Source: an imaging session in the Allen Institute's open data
# A motionless grating appears to hold down half the interneurons in superficial visual cortex

For fifteen minutes a mouse faced black and white stripes that turned a quarter circle every seven seconds or so, each turn followed by a free drop of water. The lesson was meant to be that change predicts reward. The inhibitory neurons of its primary visual cortex gave that event only a brief, small response. They responded far more when the stripes finally went away: their mean calcium signal jumped to three times its task level and stayed there, while the animal sat nearly still.

The stripes had apparently been holding these cells down, most firmly near the cortical surface. A small, deeper group did the opposite and fell quiet without them. And between turns the interneurons carried a steady signal that the task did not require. They distinguished gratings of the same orientation, apparently by where the black and white bars lay, about as strongly as they distinguished one orientation from the other.

## The circuit and the experiment

Cortical interneurons inhibit excitatory cells, but they also inhibit one another. Parvalbumin (PV) cells act near the cell bodies of excitatory neurons. Somatostatin (SST) cells act on dendrites and on most other interneuron classes. VIP cells mainly inhibit SST cells, and the interneurons of layer 1 supply slow inhibition to the uppermost dendrites. A stimulus that excites one class can therefore silence another.

In this adult male mouse, inhibitory neurons of all classes were targeted with the calcium indicator jGCaMP8s. Eight planes, 400 µm wide and 27 to 302 µm deep, were imaged about eleven times a second, covering layer 1 and layer 2/3. They held 426 cell bodies with a clear signal. Below, "upper" means the 155 cells at 27–108 µm and "deep" the 166 at 222–302 µm. Activity is given as ΔF/F, the fractional rise in fluorescence above a cell's baseline. The cells' molecular classes were not identified, so every class name attached to them here is a guess.

The session is the first stage of training in a change-detection task (Groblewski et al., 2020). A static, full-screen grating took one of four angles and turned by 90° on 121 occasions. Water followed about 0.1 s later, whatever the mouse did. About 20 s without a grating, presumably a blank screen, came before and after.

The mouse licked within 1.5 s of 89 changes, typically after 0.36 s. Its licking became more economical: it licked in the two seconds before 80% of the first thirty changes, but before only 7% of the last thirty. That could be learning or fading thirst. It fidgeted often but hardly ran, exceeding 5 cm/s for less than 2% of the time.

## The end of the grating releases the upper layers

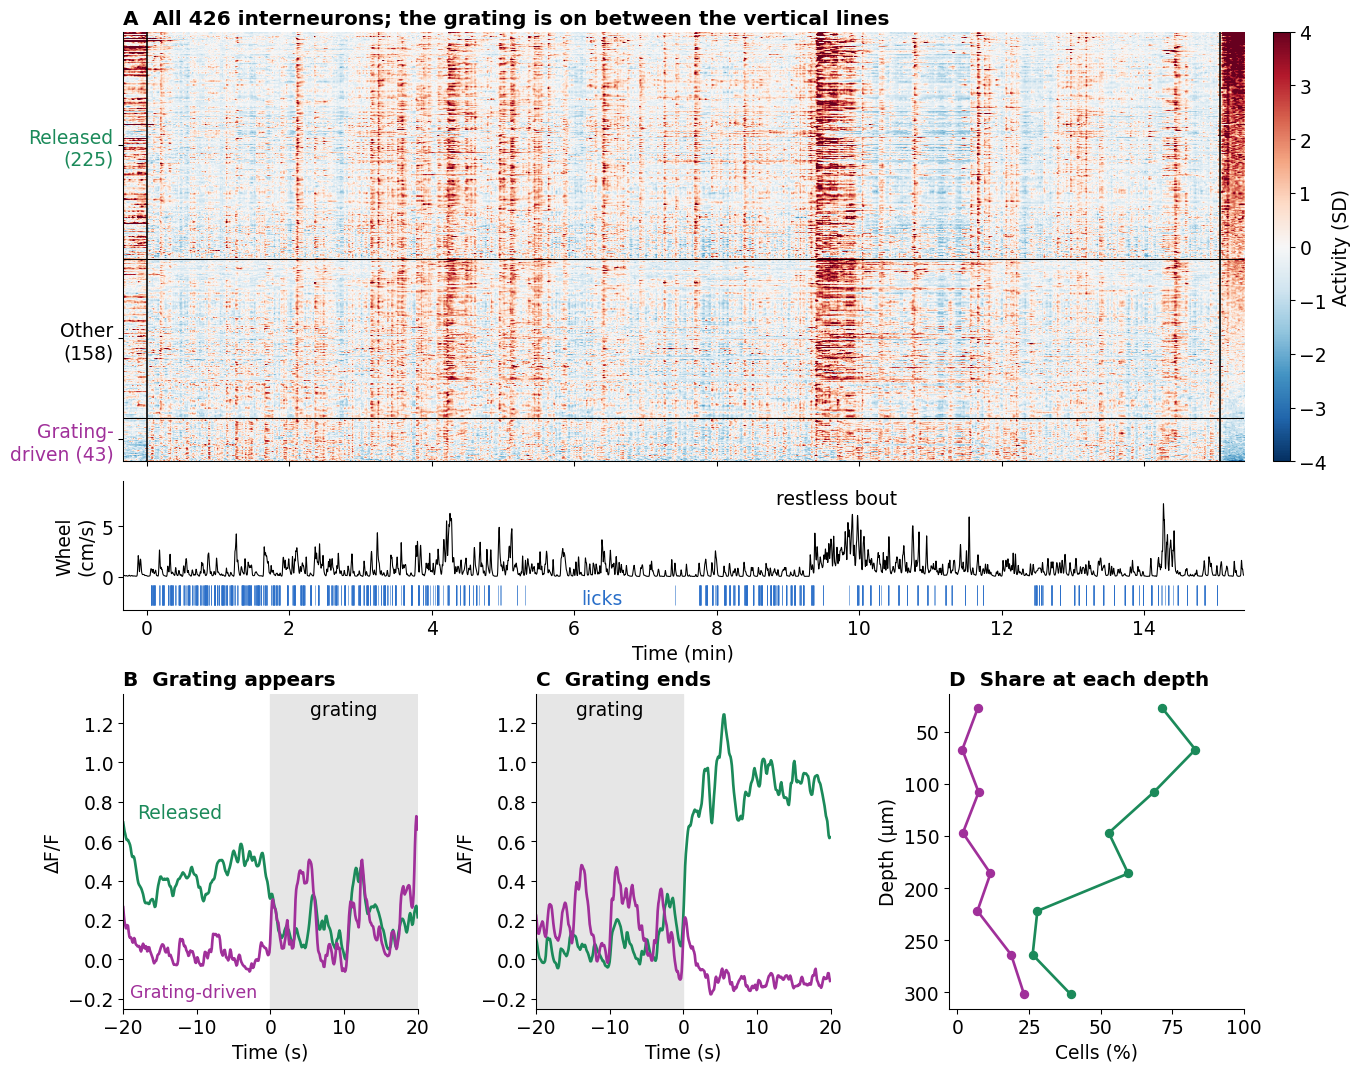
When the grating ended, mean activity rose from 0.11 to 0.58, against a task average of 0.19. This was no passing off-response. Activity was as high in the last five seconds of the recording as in the first five after the grating. In 225 cells (53%), called released cells here, it exceeded 95% of equally long stretches of the task.

Release depended on depth (panel D). It involved 75% of upper cells and 30% of deep cells, and the median rise was 0.85 at 27 µm but only 0.08 at 302 µm.

Movement does not explain it, since the wheel turned no more after the grating than just before (0.37 against 0.45 cm/s). The rise was present in raw fluorescence and survived subtraction of the surrounding mesh of axons and dendrites, the neuropil. The start of the session gave a mirror image, though with much less dependence on depth: as the grating appeared, the released cells fell from 0.43 to 0.19, and three quarters of them declined individually. That fall is probably understated, because the baseline is unreliable so early. In absolute fluorescence these cells were about as bright before the task as after it.

Each transition happened only once, however, and the water began and ended with the grating. Surprise or arousal without movement may have contributed.

Other work suggests who these cells are. High-contrast drifting gratings suppress VIP cells in visual cortex (Millman et al., 2020). They also suppress the Sncg class, increasingly so as the grating grows, and some cells of the Lamp5 class that populates layer 1 (Bugeon et al., 2022). The released population is probably a mixture of these.

## One cell in ten needs the grating

Forty-three cells went the other way. When the grating ended they dropped from 0.20 to −0.10, below their usual baseline and below 95% of their task activity. The neuropil around them brightened, and before its subtraction only 25 of them dimmed. Their behaviour at the other end of the session argues against a chance lull: 38 of the 43 rose when the grating first appeared, on average from 0.03 to 0.20. These grating-driven cells lay mostly low in the column, 28 of them in the deep planes.

They resemble SST cells, which respond strongly to large gratings (Bugeon et al., 2022). SST cells inhibit VIP cells, and in auditory cortex they tightly control the sensory responses of layer 1 interneurons (Abs et al., 2018). The simplest hypothesis is that the grating keeps a small number of SST cells active, and that their ascending axons hold down a much larger number of other interneurons. The recording shows the opposed activity that this predicts when the grating came and went, but not the connections. During the task the two groups as a whole were not opposed, and from second to second they often rose together.

## Interneurons tell a grating from its half-turned twin

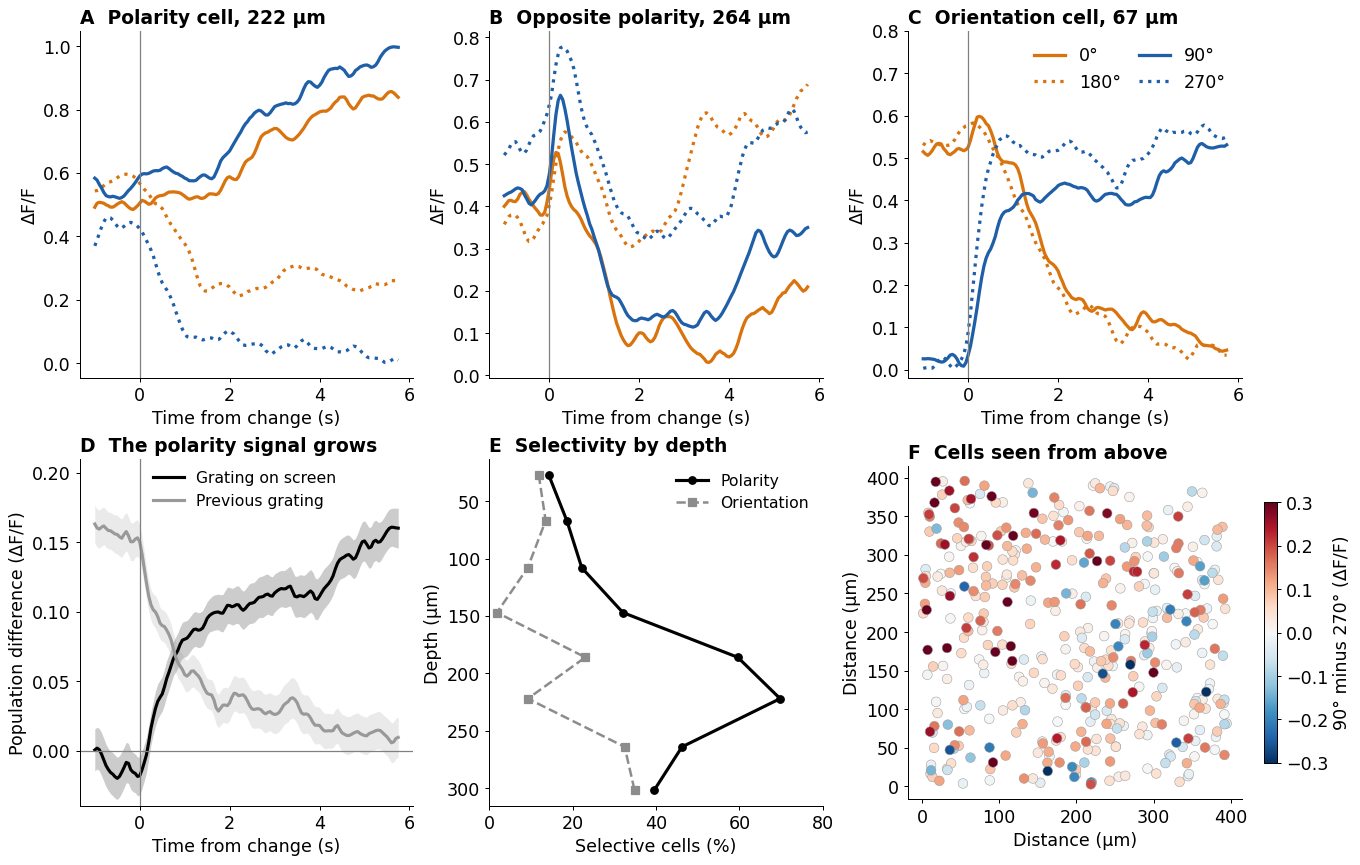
The gratings at 0° and 180° have the same orientation, as do those at 90° and 270°. If an edge lay at the centre of the screen, as the published protocol specifies for the next stage, a half turn simply swaps black and white. I call that difference polarity. A cell that cared only about orientation would ignore it.

Yet between 2 and 5.5 s after a change, 161 cells (38%) distinguished the members of at least one such pair, where chance would give about four. About twice as many told 90° from 270° as told 0° from 180°. Only 76 cells (18%) distinguished the two orientations. The cell in panel A held 0.85 for the 90° grating and 0.05 for the 270° grating. Across the population, gratings of opposite polarity produced patterns that differed by 0.11–0.13 per cell, and perpendicular gratings by 0.09–0.13. The pattern identified which of the four gratings was on the screen in 97% of held-out trials.

The signal did not fade under the unchanging image (panel D). It was 0.09 at 1–2 s and 0.15 after 5 s, and it was still fully legible just before the next change. Meanwhile the trace of the previous grating fell to about a third within 1–2 s. Slow calcium accumulation may account for some of the growth, as may recovery from the dip that follows each change, but calcium left over from the onset could only decay. The cells were evidently receiving continued, selective input.

Polarity cells were commonest in the middle of layer 2/3, rising from 14% of cells at 27 µm to 70% at 222 µm and falling to 40% at 302 µm (panel E). They also largely agreed: 133 favoured 0° or 90°, and only 28 favoured 180° or 270°. The grating-driven cells were the dissenters. Of the 23 that were selective, 15 took the minority side (panel B), compared with 13 of the 138 other selective cells. The deep majority cells were, on average, about as active with their favoured gratings (0.26) as with no grating (0.30). Much of their preference thus seems to be suppression by the other two gratings (0.06–0.12).

Preference for 90° over 270° changed gradually across the cortex (panel F). The correlation with position was 0.33 for cell bodies and, within planes, 0.78 for neuropil, and the gradient ran in a similar direction in all eight planes. The other pair showed no reliable gradient among cell bodies.

Movement and licking could not predict polarity (47% correct, chance 50%), and allowing for them or for neuropil left about as many selective cells. The preferences repeated between the two halves of the session. Stray screen light is an unlikely source, since cells in the same plane had opposite preferences and the signal took seconds to build.

The probable explanation is the map of visual space. This small patch of cortex views a small patch of screen, and if the bars are wide, one bar or edge will dominate it. Interneurons that pool their neighbours would average away orientation preferences, which are intermingled in the mouse, but keep whatever those neighbours share about local light and dark. Receptive fields were not mapped, so this remains an interpretation.

## The rewarded change is a brief event in the deep cells

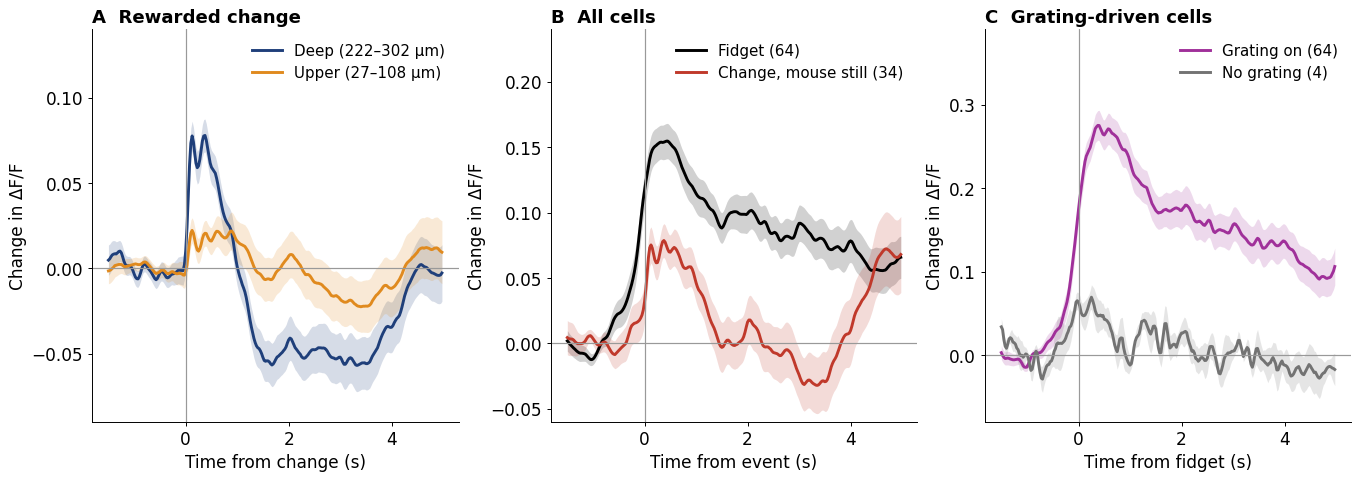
Each turn of the grating produced a quick response in 152 cells (36%). In the lower planes it began within about 50 ms and peaked near 110 ms, so it was under way before the water came and well before the tongue moved. Its depth profile was the reverse of the release: 57% of deep cells responded, against 23% of upper cells, with mean sizes of 0.066 and 0.018 (panel A). Of the 43 grating-driven cells, 38 responded. This timing and depth fit excitation arriving from the thalamus by way of layer 4. The response showed no trend over the 121 pairings with water.

A dip followed. From 1.5 to 3.5 s after the change, 125 cells (29%) fell below their earlier level, and the deep cells dropped by 0.05 on average. Licking alone is an unlikely cause, because 38 bouts of licking between rewards raised activity instead. When the mouse had been still beforehand, the deep cells started low and fell by only 0.02, but after equally still moments without a change they climbed by 0.1 or more. A change and a drink seem to hold activity back even in a still mouse.

Drinking left little mark on the upper cells. VIP cells across the cortex are known to respond to reinforcement (Szadai et al., 2022), so the upper planes might have been expected to light up with each drop. From 0.3 to 1 s after the change about a quarter of upper cells rose, but the overall rise was only 0.02, equal on 82 trials with sustained licking and 26 with none. This is weak evidence, since water came on every trial and most lickless trials fell in one stretch, when the spout may have missed licks. Perhaps a free, predictable drop is a poor stimulus for cells that the grating is already suppressing.

## A fidget recruits more interneurons than a change

Small movements of the wheel between changes activated 327 cells (77%) and suppressed six. Over 64 such fidgets, mean activity rose by 0.14 in the first second. That is twice the 0.06 that followed a change when the mouse had been equally still (panel B). The cells rose with the wheel or slightly ahead of it, and they stayed raised for several seconds.

Shared surges were the ordinary texture of this circuit. The population produced 209 surges of at least 0.1 during the task, typically 4 s apart and 1.3 s wide, with about four cells in five rising in each. Only 23% peaked in the second after a change, where chance would give 13%.

The grating-driven cells answered fidgets strongly, by 0.25, while the grating was there. Four fidgets of similar size without a grating raised them by just 0.04 (panel C), whereas the released cells rose about equally on average (0.11 and 0.08). Four events are few, and three fell in the quiet period that defined these cells, but the contrast argues against a simple artefact of brain motion. It also recalls the finding that SST cells respond to locomotion during visual stimulation and hardly at all in darkness (Pakan et al., 2016).

Two mechanisms could produce this. Arousal could amplify a standing visual input. Alternatively, the eyes could move with the body, as they do when head-fixed mice attempt head turns (Zahler et al., 2021), sweeping the stripes over the retina. Without eye measurements these cannot be separated.

## One restless bout leaves a different set of interneurons active

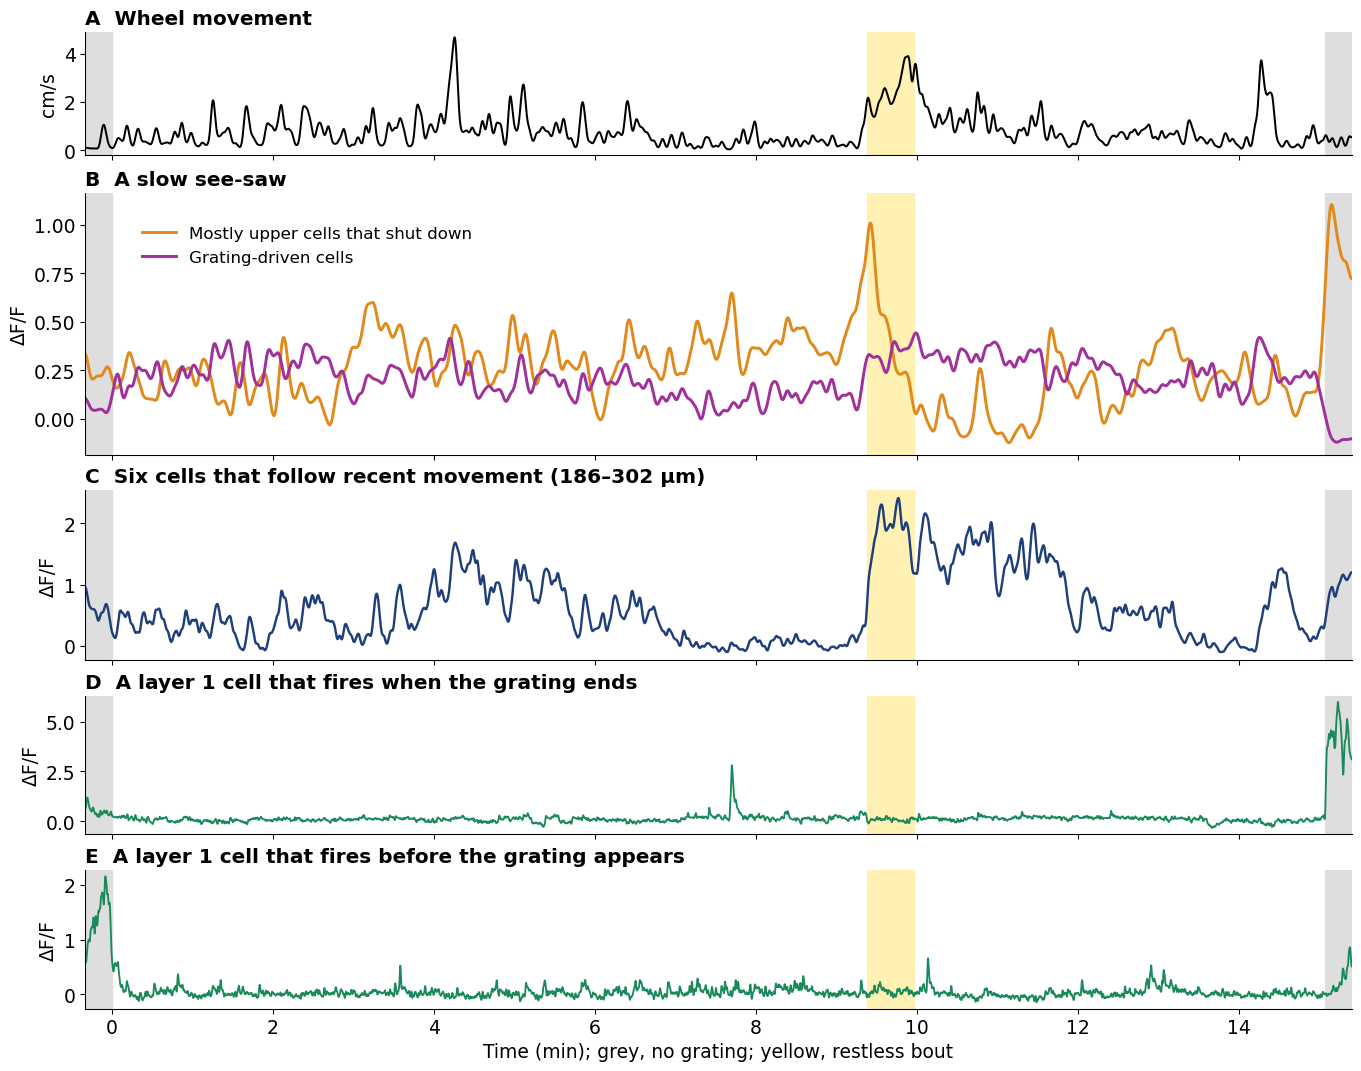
Nine and a half minutes in, after an unusually calm spell, the mouse all but stopped licking and rocked the wheel for about 35 s. No cause was recorded, though technicians may adjust the spout during this stage. Mean activity quadrupled, from 0.14 to 0.57, and 86% of cells rose. Agitation can evidently override the suppression by the grating, and this was the only stretch of the task to rival the final release.

Over the next minute and a half the mouse remained about three times as mobile as before, while mean activity returned to 0.14. The unchanged average hid an exchange. Sixty-seven cells now sat more than 0.2 below their former level, and 50 of them were upper cells. Fifty-nine sat more than 0.2 above it, and only four of those were upper cells.

The cells that shut down had at first joined the burst, going from 0.37 to 1.09 in its first five seconds, before sinking to −0.02 (panel B). The grating-driven cells doubled, from 0.14 to 0.29. Both groups had moved much of the way back three to four minutes after the bout began.

There were signs of the same see-saw earlier. During the first seven and a half minutes, the slow fluctuations of these two groups were opposed (correlation −0.48), although only in the first half of that time, and their fast fluctuations were not. The focal plane drifted by no more than 1.5 µm, too little to be a plausible cause.

Interneuron subtypes are known to differ in their preferred brain state, with opposite preferences even among the Lamp5 cells (Bugeon et al., 2022). Sustained arousal may act on them directly through neuromodulators, or it may strengthen the grating-driven cells, which then silence the layers above.

## A few cells keep very different time

Most of these interneurons varied continuously rather than firing in rare events. Strongly burst-like activity, meaning a skewness above 2, marked 23% of upper cells and 5% of deep ones. The extreme cases lay in layer 1. One cell at 27 µm exceeded a ΔF/F of 1 for only four seconds of the whole task and ignored the restless bout. When the grating ended it leapt to an average of 4.3 (panel D). Another in the same plane averaged 1.5 before the grating appeared and 0.03 during the task, and it began to climb again only in the last seconds of the recording (panel E). The grating may impose their sparseness, though each was strongly active in only one of the two periods without it.

Six cells at 186–302 µm behaved much like a gauge of recent exertion (panel C). They rose from 0.04 to 1.9 during the restless bout and still averaged 1.5 over the following minute and a half. Earlier in the session their average followed wheel movement accumulated over the previous 20 s or so (correlation 0.84) much better than movement in the last second (0.53). The population as a whole followed the last few seconds best. The six also climbed from 0.2 to 1.0, without exertion, when the grating ended. A slowly clearing neuromodulator could give these cells their long memory, though slow calcium handling could contribute.

Finally, one cell at 67 µm did what a textbook orientation-selective neuron should, at a depth where few cells distinguished orientations. It held 0.44 and 0.52 for the two gratings of one orientation, and 0.12 and 0.09 for the other two, regardless of polarity (second figure, panel C). It may sample a few like-tuned excitatory cells instead of the whole neighbourhood.

## What this suggests

In this one mouse, at the first stage of training, the inhibitory circuit was shaped more by the supposedly empty wait than by the changes. The standing image seemed to favour a small deep group over a large upper one, its polarity adjusted that balance, and one restless bout tipped it further for minutes. If the upper cells include those that gate feedback and plasticity in dendrites, a continuous grating may keep that gate in one position for most of this first lesson. Later training stages insert grey gaps between stimuli. A testable prediction is that the released cells will become active in those gaps, and that the grating-driven cells will prove to contain somatostatin.

